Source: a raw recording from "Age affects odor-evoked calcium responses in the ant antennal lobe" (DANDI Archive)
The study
The authors image the antennal lobe of clonal raider ants (Ooceraea biroi) about two weeks old (nurse-like) or two months old (forager-like) and ask whether odour coding differs with age. Ants received five general odorants, two alarm pheromones or paraffin oil solvent; odours were at 3% or 48%.

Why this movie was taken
It is one of many recordings in that comparison, not chosen for what it shows. A living 61-day-old worker (clonal line B; ie1-DsRed, ObirOrco-QF2, 15xQUAS-GCaMP6s) was given 3% 4-methyl-3-heptanol, an alarm pheromone, triggered from 2.4 to 7.4 s. GCaMP6s reports calcium in Orco-positive olfactory sensory axons in the glomeruli of the right antennal lobe; up is lateral, right anterior, though the picture may be rotated or mirrored. Top row: mean of 4 planes 25-70 µm deep; bottom: 4 planes 85-130 µm deep. Left: fluorescence, contrast fixed per row. Right: dF/F against the first 3 volumes (dark grey none, brighter a rise, black a fall). 40 two-photon volumes, 1.21 s apart, 0-47.18 s; 0.385 µm per pixel. Only 8 of 33 planes are used, so some glomeruli are missed. Planes were aligned in x and y only: depth shifts can cause flicker or mottling, and bleaching slow dimming.

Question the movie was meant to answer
Does calcium in the glomeruli change around the odour, and if so where, when and for how long?

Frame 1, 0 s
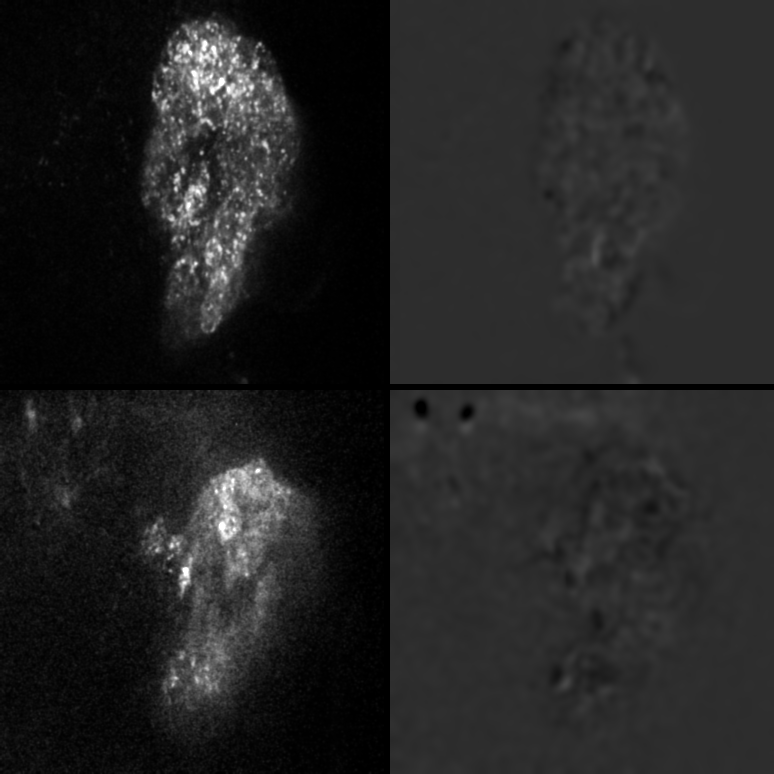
The antennal lobe is the ant's first olfactory relay. Olfactory sensory neurons in the antenna combine the co-receptor Orco with an odorant receptor, and each sends an axon into the brain; from other work, axons with the same receptor generally converge on one glomerulus, where they excite projection neurons and are shaped by local interneurons. GCaMP6s sits only in the Orco-positive axons, so it reports calcium entering the sensory terminals as spikes arrive, the step that drives transmitter release, and not the activity of the unlabelled partner neurons. Clonal raider ants have about 500 glomeruli, and earlier work found that alarm pheromones activate only a few of them. The test here is whether 3% 4-methyl-3-heptanol does so in this old, forager-like worker.

The odour has not been triggered, so the axons show only their unstimulated signal. Resting GCaMP outlines a densely innervated, speckled lobe in the shallower planes and patchier terminals deeper, where scattering probably blurs them; this brightness mixes axon density, expression and baseline calcium. No glomerulus-sized rise appears in the dF/F, but this volume belongs to its own baseline, so flatness alone cannot show that the axons are silent. The two dark spots in the deeper planes lie outside the lobe, beside faint bright rims, which suggests slight tissue movement rather than falling calcium.

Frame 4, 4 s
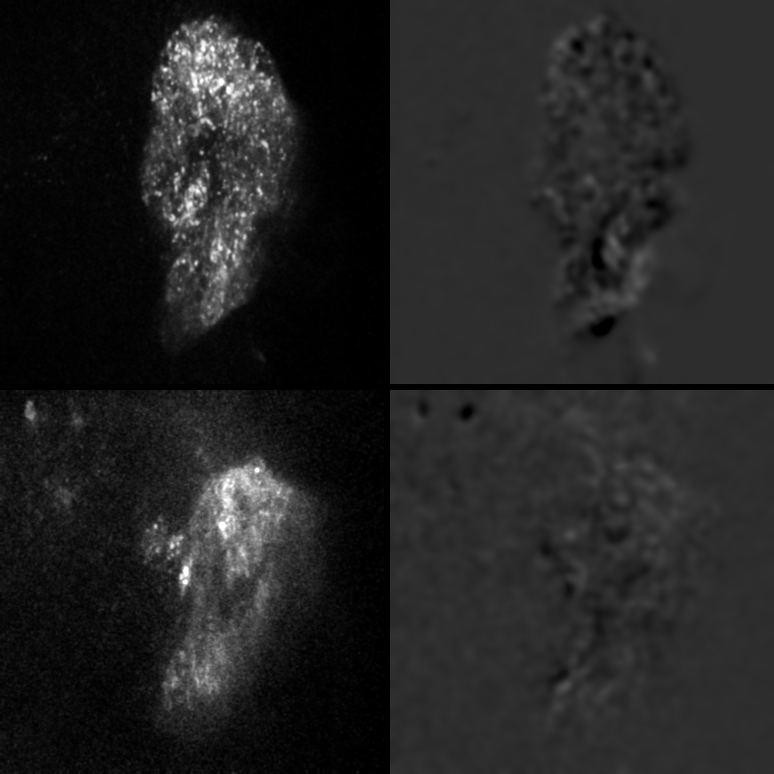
The narrow end of the lobe moves in the first volume after the odour trigger, and no glomerulus can yet be called active. This end, medial if the stated orientation holds, retracts by about 1.5 µm at its tip and its outline becomes oblique. In the dF/F, dark crescents there lie beside bright rims, as expected when labelled axons leave one place and enter another, whereas odour-driven calcium entry should fill a compact glomerulus with a rise and no matching loss. The rest of the shallow lobe turns finely mottled and the deeper terminals barely change, which fits an uneven shift or tilt in depth.

Not all the movement waited for the odour. The two spots outside the lobe had already swung from dark to bright by 1 s, before the trigger, and at 4 s they are dark again. The narrow end, though, changes about two and a half times more across the trigger than between earlier volumes. Muscle contraction or gut movement could be tugging the brain, possibly as the ant reacts to the odour or airflow, but one coincidence cannot show that. A weak response in the displaced region could be hidden.

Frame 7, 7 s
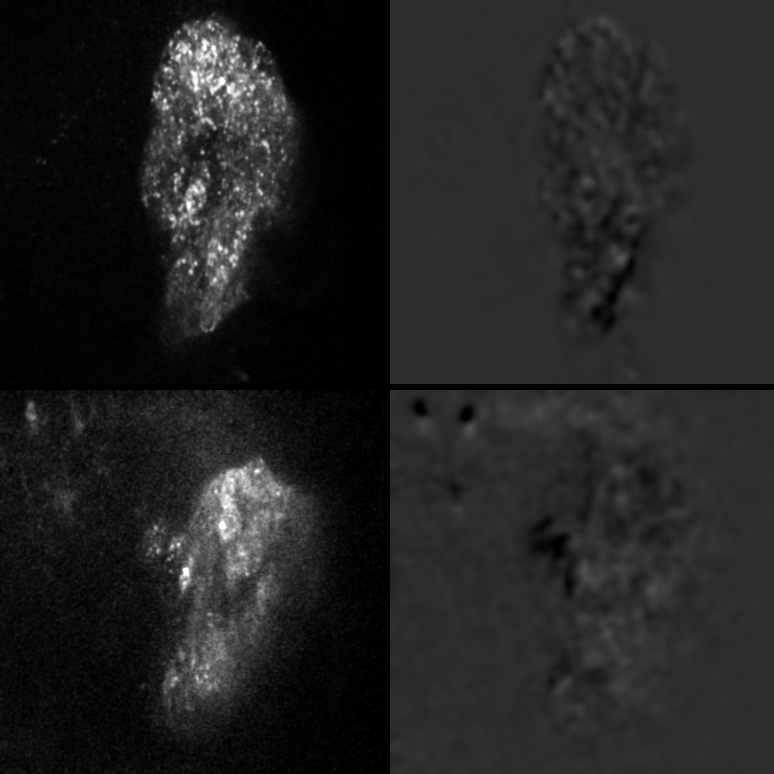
The odour is still being delivered, yet no glomerulus shows a clear, sustained calcium rise, and tissue movement still dominates. In the shallow planes, the narrow end holds its displaced shape through 5 s, then partly relaxes. By 7 s, a thin dark strip along one edge shows labelled axons withdrawing from that border rather than losing calcium.

Deeper, axons at the narrow end brighten at 5 s, weaken at 6 s and are only faintly raised by 7 s. Odour-driven calcium entry that adapts quickly could do this, but the patch is diffuse and appears as the opposite flank also brightens, so a shift in depth is at least as likely. Within that flank band, one spot of terminals rises about 17% at 5 s, falls to 4% at 6 s and reaches 8% at 7 s. This could be the start of an odour response, but it is not yet separable from the wider brightening.

The small terminal cluster beside the deep lobe darkens progressively and also fades in raw fluorescence. Odour-evoked suppression of these axons is possible, but the cluster is probably leaving the sampled depths: the two spots outside the lobe, with faint bright rims on one side, show movement continues there too.

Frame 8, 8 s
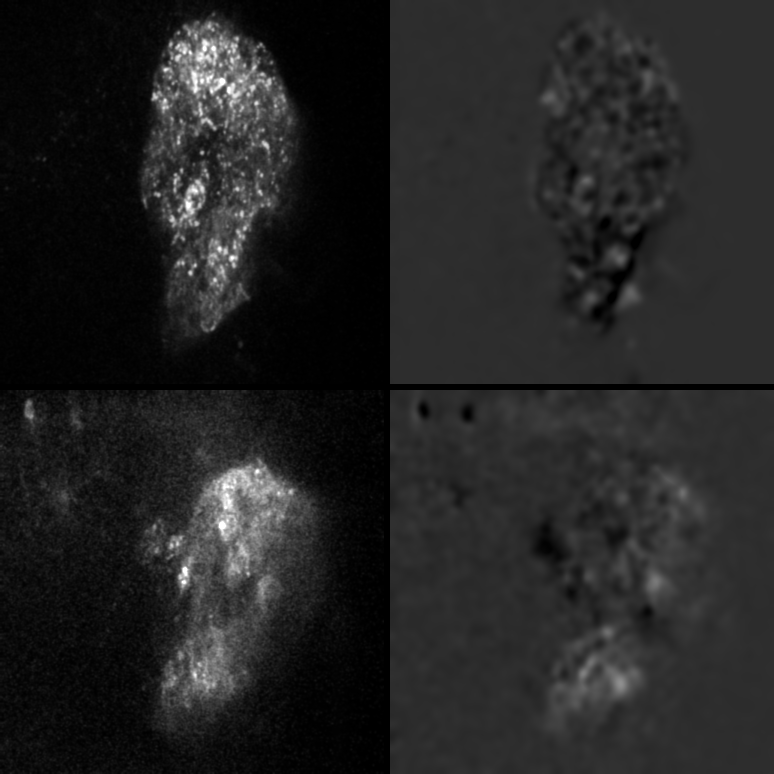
Axons in one compact patch on the deep lobe's flank brighten just after the trigger ends, and this is the best candidate yet for an odour-activated glomerulus. The patch, faint at 7 s, rises to about 30% over an area roughly 8 by 7 µm. In another recording of this ant given the same odour, terminals at the same site also stay low until 7 s and jump in this same volume; in a third, with the related 4-methyl-3-heptanone, they rise during delivery. That repetition favours calcium entry into one glomerulus, although the tissue moved in those recordings too and a dark spot beside the patch still fits some displacement.

The lobe also shifts at this step, and axon terminals at its narrow end brighten in the deeper planes, as they did at 5 s. The rise is visible in raw fluorescence, but it spans the whole narrow end as streaks and patches instead of filling one glomerulus. In the shallow planes, the dark border strip at that end deepens beside new bright patches. Gain at one depth with loss at another suggests that the tissue is tilting or sliding in depth, bringing more labelled axons into the deep planes. The small neighbouring cluster stays dark.

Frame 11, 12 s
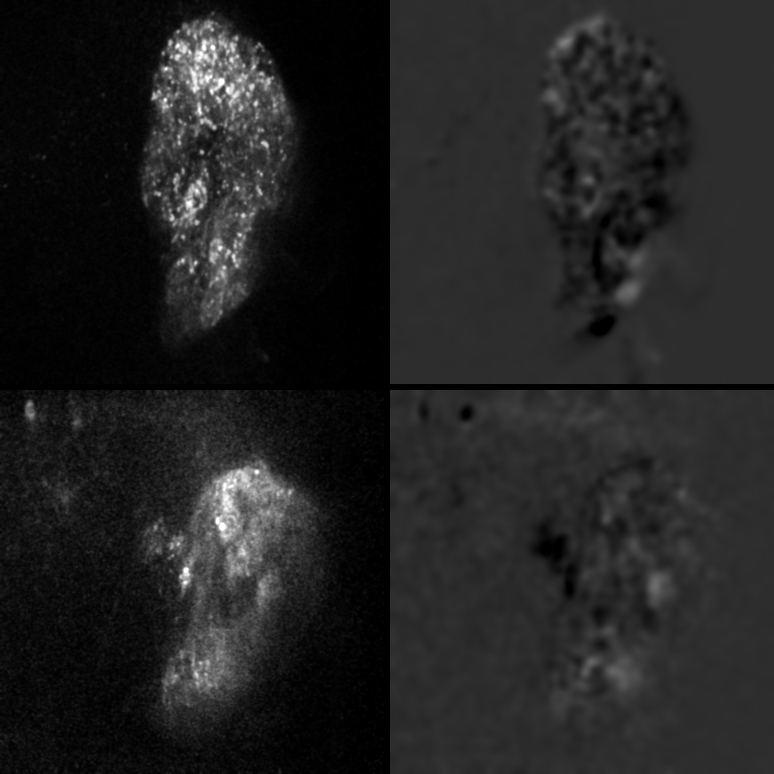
The deep axon terminals at the narrow end lose most of their brightening over the 4 s after the odour trigger ended, leaving a smaller, diffuse rise on one side. Waning calcium entry could produce this, but the tissue is still moving. Between 10 and 11 s the shallow narrow end shifts again, leaving a compact loss at its tip and a rise along the adjoining edge, and the deep brightening weakens at the same step. A changing depth therefore remains the simpler reading for much of it.

The compact flank patch behaves differently: it holds between about 23 and 29% while the narrow end falls by more than half, and the dark spot beside it weakens and returns without a matching change. Fluorescence summed over a window about twice the patch's width is also raised, so axons sliding sideways within the plane do not explain it. That strengthens the case for one active glomerulus, perhaps with lingering odour or prolonged firing, though terminals moved in depth and held there could still contribute.

The small neighbouring cluster stays dark, and the loss now extends along the adjacent lobe edge, favouring displacement over suppression.

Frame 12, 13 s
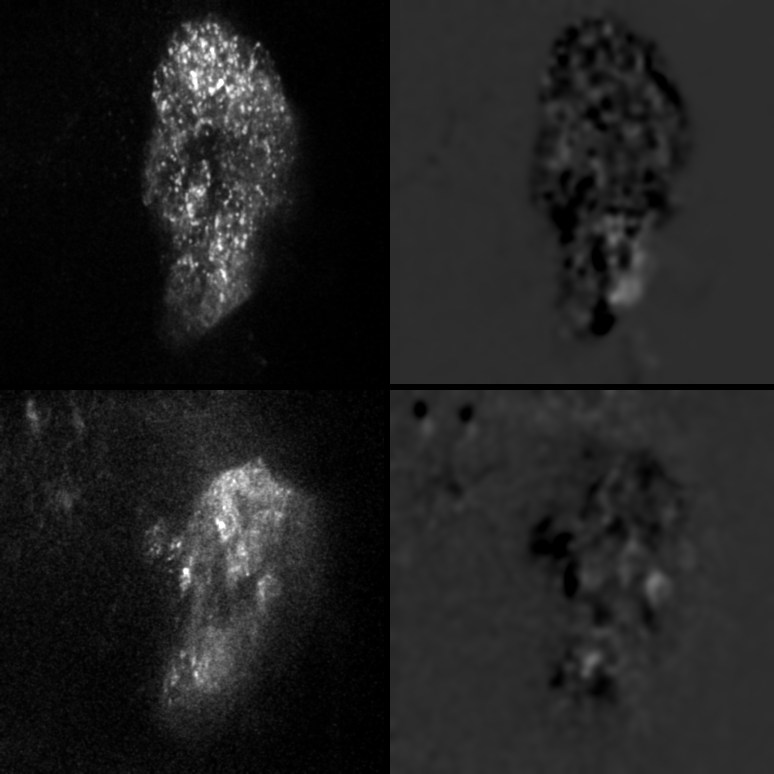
The whole lobe shifts again about 6 s after the odour trigger ended, and this movement accounts for most of the new signal. In the shallow planes, the axon-poor centre opens wider in raw fluorescence, losses deepen at the waist and along the opposite upper border, and the rise along the narrow end's edge broadens beside its dark tip. The sampled planes are probably cutting the lobe at a different depth or tilt. Both spots outside the lobe are dark with bright rims on the same side, so tissue beyond the lobe moves too.

Deeper, the diffuse rise on one side of the narrow end disappears within this one volume, leaving a small bright spot among losses. Calcium clearance could contribute, but so abrupt a loss during a shift favours displacement.

The compact flank patch persists, yet its terminals now look more ring-like in raw fluorescence. This could be an active glomerulus, or one seen at a new depth, so persistence through this shift does not settle the question.

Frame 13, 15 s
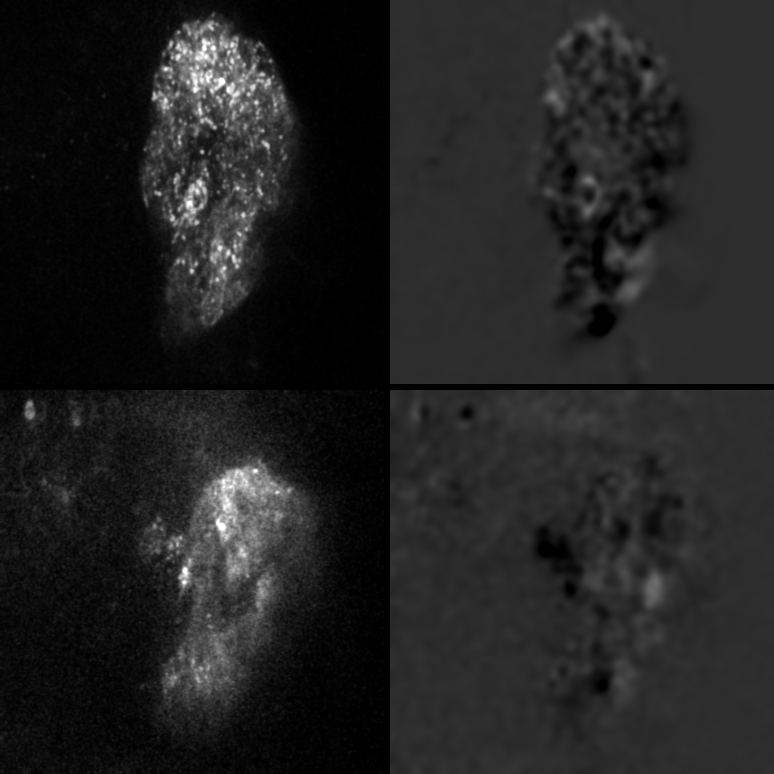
The lobe moves back part of the way about 7 s after the odour trigger ended, and several apparent calcium changes reverse with it. In the shallow planes, the axon-poor centre narrows again and the losses at the waist and upper border shrink, while the rise along the narrow end's edge weakens and the dark tip stays. The spots outside the lobe also change, one becoming a bright and dark pair. Such linked reversal supports the tilt or depth shift inferred at 13 s.

A ring of terminals returns near the shallow centre, with a rise around a dark core. The same ring was present at 10-12 s and vanished in the shift at 13 s. In other insects, sensory axons often end mainly in a glomerulus's outer rim, so this is probably one glomerulus cut again through its middle rather than newly active.

Deeper, the small bright spot at the narrow end disappears. The flank patch persists, but its ring-like terminals become an elongated streak, so a changed section through this glomerulus probably adds to any lasting calcium elevation.

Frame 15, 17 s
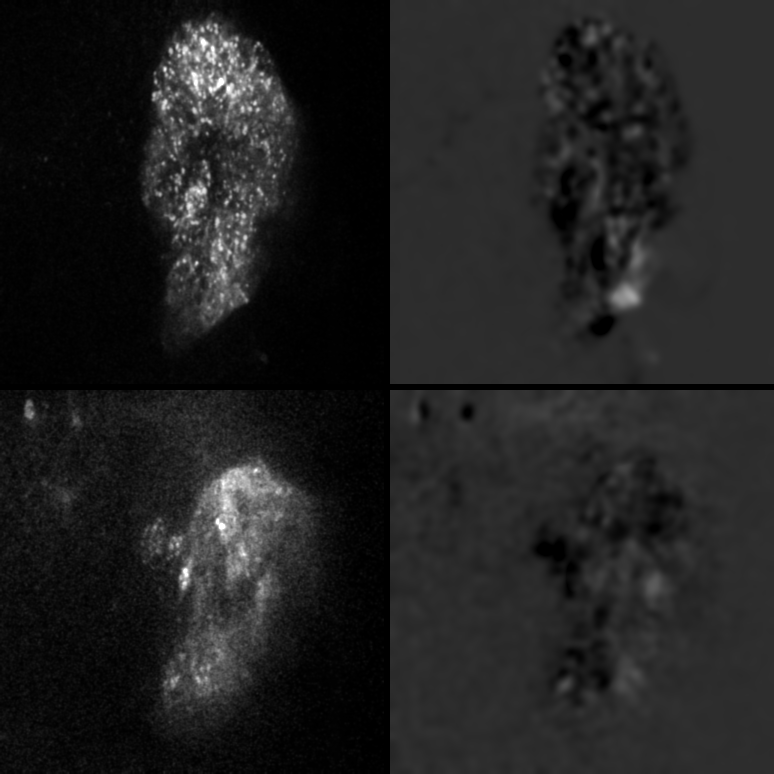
The lobe keeps shifting about 9 s after the odour trigger ended, and the strongest shallow rise so far probably comes from axons moving into a new place. The rise along the narrow end's edge, present since 10-11 s, concentrates at 16 s into a compact, glomerulus-sized patch and strengthens to about 40% at 17 s. Raw fluorescence shows that border pushed out into a pointed corner there, so labelled terminals now occupy formerly dim space. The neighbouring dark tip nearly vanishes at 16 s and returns at 17 s, while the spots outside the lobe also change, confirming movement. Late calcium entry remains possible, since the rise outlasts the tip's brief recovery.

The ring near the shallow centre loses its clear rise as its terminals become a filled clump, supporting a changed section through one glomerulus.

Deeper, the flank patch rounds up at 16 s and is fainter at 17 s, though still about 18% above baseline. This may begin the return expected of a decaying calcium response, but new losses at the deep narrow end show that depth is changing too.

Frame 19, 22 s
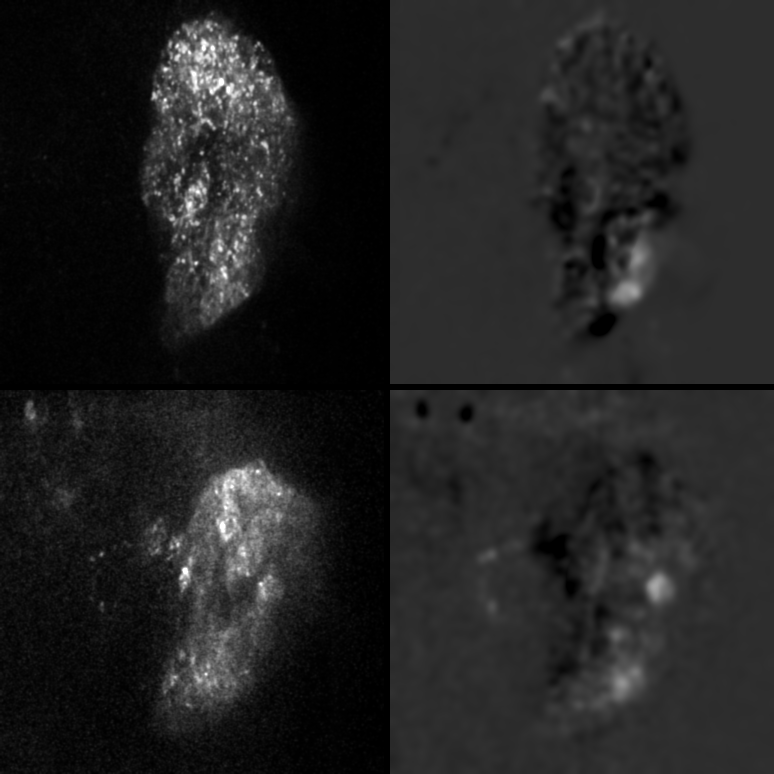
The flank terminals in the deeper planes brighten again instead of decaying, so the fading at 17 s was not the start of a calcium recovery. The rise strengthens by 18 s, more than 10 s after the trigger ended, and reaches about 46% at 22 s, its highest so far, when raw fluorescence shows a compact, rounded clump. The patch never fell to baseline in between, so prolonged firing of one glomerulus fits at least as well as renewed firing. GCaMP6s decays within seconds once calcium entry stops, so such length needs lingering odour, continued input or slow calcium clearance. In another ant of this study given a strong general odorant, several glomeruli stayed raised for more than 20 s, so a long response is plausible here. The patch's changing shape shows that depth also alters its measured size.

The deep narrow end brightens at 18 s, shows losses at 19 and 21 s, then brightens again. The shallow narrow-end edge also weakens and recovers, as repeated tilting would produce. A faint arc of labelled puncta appears beyond the small cluster at 21-22 s, probably terminals or processes newly brought into these planes. The cluster itself stays dark, so the tissue has not returned to its starting position.

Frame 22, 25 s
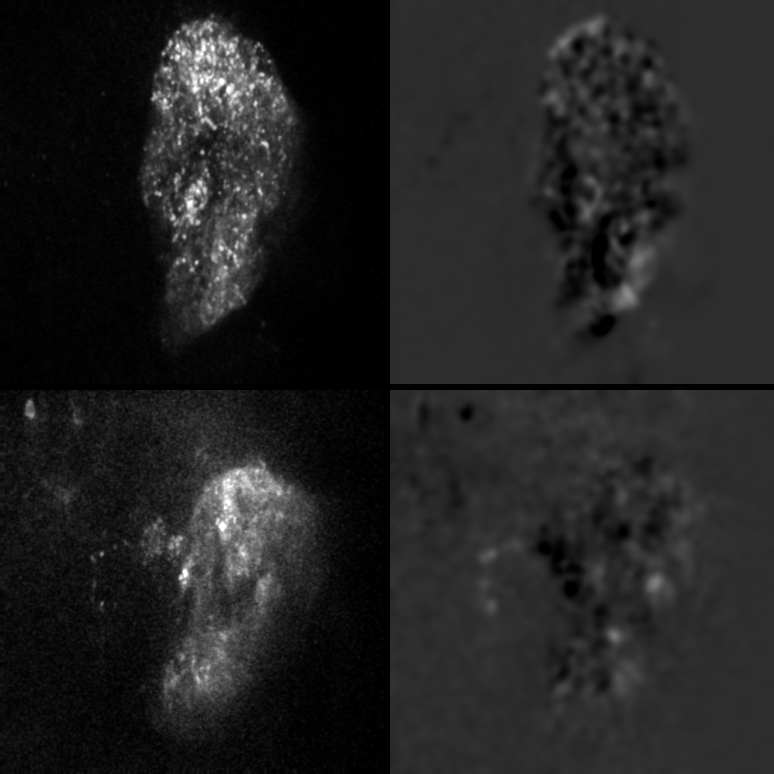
The flank terminals in the deeper planes lose part of their signal about 16-18 s after the odour trigger ended, but the lobe is still moving and calcium clearance is not the only explanation. The patch shrinks at 23 s and dims through 25 s, while its raw fluorescence changes from a rounded clump to a narrow streak, as at 15 s. This repeated change of shape favours another section through the same terminals, although falling calcium could add to it.

The deep narrow end shows curved streaks at 23 s, then mixed losses and one small bright spot, sharpest at 23-24 s. The spots outside the lobe brighten at 23 s and darken again, marking a brief shift at that step. In the shallow planes, the compact edge rise weakens through 24 s as the pointed corner recedes, then partly recovers at 25 s, supporting displaced axons. By 25 s coarse mottling covers the broad end beside a bright rim, so that end has shifted too. The arc of puncta persists, and no glomerulus shows a clear new response.

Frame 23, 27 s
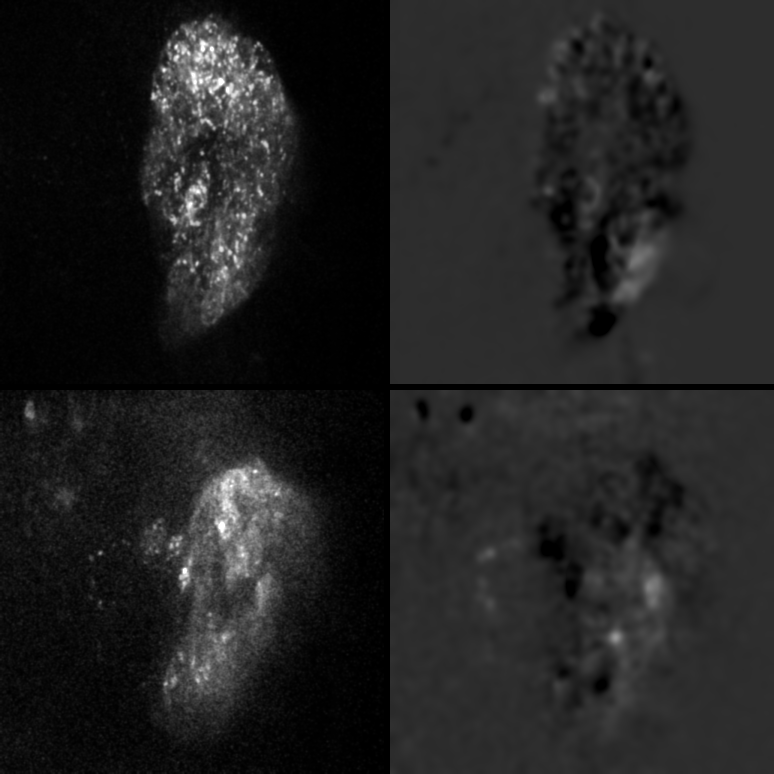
The lobe tilts again about 19 s after the odour trigger ended, so the axon terminals change position on both flanks and no clear odour response emerges. In the shallow planes, the narrow end's pointed corner smooths out, and its compact rise spreads into a broad band along that edge while the dark tip enlarges. Labelled axons have probably slid along the border. The broad end loses its bright rim and much of its coarse mottling, so it has partly moved back.

Deeper, the flank terminals brighten again as a longer streak within a faint, wider rise, while losses gather further along the same flank toward the broad end. This paired gain and loss favours displacement over renewed calcium entry. The brightening also weakens the 25 s link between a streak-like section and dimming. Both spots outside the lobe are now dark and the arc of puncta fades, so tissue beyond the lobe has shifted too. The small cluster stays dark.

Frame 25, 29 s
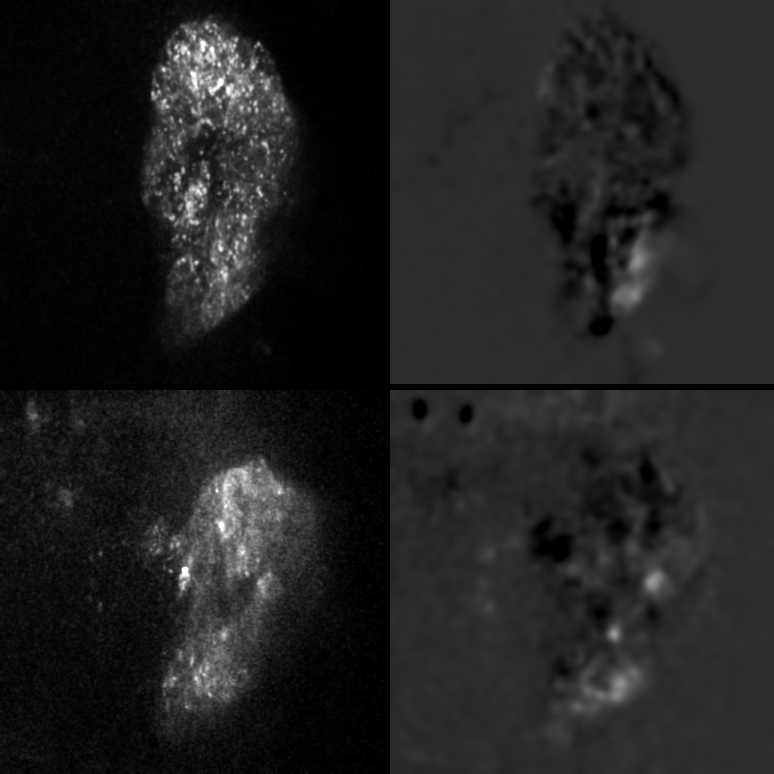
The lobe shifts again about 21 s after the odour trigger ended, and axon terminals at the deep narrow end brighten once more. At 28 s they show rises and losses side by side, with a faint band up the flank. By 29 s the rise spans much of the narrow end as a curved, patchy area, and raw fluorescence brightens there too. Similar brightening came at 5, 8, 18 and 22 s, though the odour was triggered only once, so this region probably moves in and out of the sampled depths. Spontaneous firing remains possible.

Movement reaches the shallow planes too: mottling coarsens across the lobe at 28 s and then eases, while by 29 s the border indents at the waist and the edge rise narrows.

The deep flank streak contracts to a compact, rounded patch with a new dark spot beside it, which favours changed position over fresh calcium entry. The small neighbouring cluster stays dark, but the loss along the adjacent lobe edge largely clears, so displacement there has partly reversed.

